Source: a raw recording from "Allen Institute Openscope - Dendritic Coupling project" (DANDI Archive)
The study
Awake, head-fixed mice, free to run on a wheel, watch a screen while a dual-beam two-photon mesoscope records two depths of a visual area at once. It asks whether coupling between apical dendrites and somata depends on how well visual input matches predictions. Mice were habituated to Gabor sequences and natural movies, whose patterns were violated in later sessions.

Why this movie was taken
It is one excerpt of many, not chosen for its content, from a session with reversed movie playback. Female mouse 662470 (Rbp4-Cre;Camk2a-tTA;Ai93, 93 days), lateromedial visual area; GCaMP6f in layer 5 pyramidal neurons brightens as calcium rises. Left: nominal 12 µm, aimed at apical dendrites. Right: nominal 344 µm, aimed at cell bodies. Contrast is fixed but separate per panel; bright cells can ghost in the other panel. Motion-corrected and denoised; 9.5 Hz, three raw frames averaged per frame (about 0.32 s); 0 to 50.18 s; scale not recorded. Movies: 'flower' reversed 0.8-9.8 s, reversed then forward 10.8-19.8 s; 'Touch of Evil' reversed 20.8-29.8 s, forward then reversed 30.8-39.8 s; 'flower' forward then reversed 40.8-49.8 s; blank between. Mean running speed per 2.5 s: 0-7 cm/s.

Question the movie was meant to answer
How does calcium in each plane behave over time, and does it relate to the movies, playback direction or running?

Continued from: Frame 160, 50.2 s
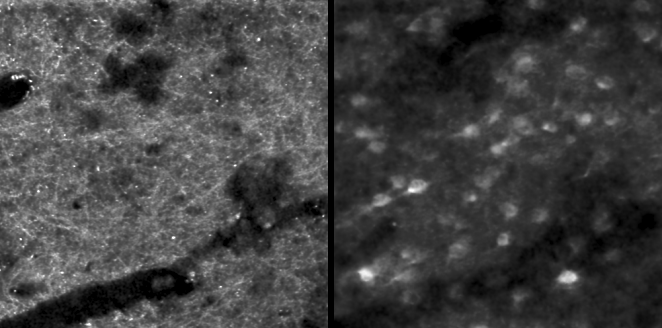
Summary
Layer 5 pyramidal neurons spike from the soma and extend an apical dendrite to a superficial tuft. GCaMP6f shows calcium entering each end through backpropagating spikes or dendritic calcium spikes. Most somata stayed near baseline while individual cells took brief turns, such as the lower-left burst at 18.9-19.6 s. Tuft calcium was usually local, with occasional multi-branch events: a right-hand process at 2.2 s, upper-left branches at 12.0 and 45.8 s, several territories in sequence at 20.5-21.1 s, right-hand stretches at 29.7 s, and a wide middle territory at 23.4, 37.2, 43.6 and 44.5-44.8 s. Every middle-territory event came with calcium in the right-hand soma or its proximal dendrites, and both upper-left events with an upper-edge soma, so these are probably two cells' own tufts. The right-hand soma also fired at 3.2, 29.4, 31.2, 33.1 and 39.4 s while its middle branches stayed dark. Coupling was therefore frequent for strong bursts but not obligatory. A small group around the lower-right soma was active together three times (8.5-10.1, 11.7-12.3, 48.3-49.9 s).

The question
The movie answers this partly. It clearly shows how calcium behaves: sparse, cell-specific bursts at depth, brief multi-branch events in the tuft plane, and repeated pairing of two somata with their own branch sets. It does not establish a relation to the movies or their direction. The right-hand cell's paired events came during reversed and presumed forward playback, activity continued during blanks (10.1 s), and the upper-right part of the 20.5 s event began before clip onset. The active share of the deep plane was similar in movies and blanks (0.39 and 0.36%); the tuft plane was more active in movies (0.25 and 0.11%), but the blanks total only a few seconds. All three group events fell in reversed or presumed reversed 'flower' playback, at different points, which is too few to claim a response. The same animal, standing still and viewing Gabor sequences, showed similar bursts and multi-branch events, so neither movies nor running is required. Running was slow and known only as 2.5 s averages; it did not track activity in either plane (r = 0.04 for tufts, 0.14 for somata), a weak test with 20 points. In V1, vision and running raised layer 5 activity without changing somato-dendritic coupling [PMC6974354].

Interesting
1. The right-hand neuron engages its candidate tuft variably: clearly at 23.4 s, not at 29.7 s, although the somatic ghost rose about as much at 29.7 s as at 37.2 s, when the branches lit. Spike frequency, tuft inhibition or apical input could gate this; small somatic events often fail to reach the tuft in V1 cells [PMC6974354]. Confidence is moderate, because the soma is clipped and the branches are not traced to it. Unclipped traces from every raw frame, then faster imaging with silencing of tuft-targeting interneurons, would test it.

2. Middle-tuft calcium falls to about a tenth within 0.6 s, whereas the unclipped ghost suggests that the soma still holds a quarter to a half of its rise at the same delay after its peak, with a tail of seconds. Clipping makes the soma look fully loaded for longer than it is. Surface-to-volume ratio, buffering or continued somatic spiking could explain the lag; slower decay and a proximal rebound at 38.2 s hint at spiking. The difference is fairly certain, its cause is not. Simultaneous electrical recording and calcium imaging would separate clearance from spiking.

3. Some tuft branches light without an evident somatic partner, such as the upper-left stretch at 21.1 s and the right-edge process at 23.0 s. This could mean local dendritic spikes or parent somata outside the deep plane. I favour the latter, because almost all tuft events were also seen in the soma in single V1 cells [PMC6974354]; confidence is moderate. Sparse labelling with reconstruction of each cell from tuft to soma, or volumetric imaging, would decide.

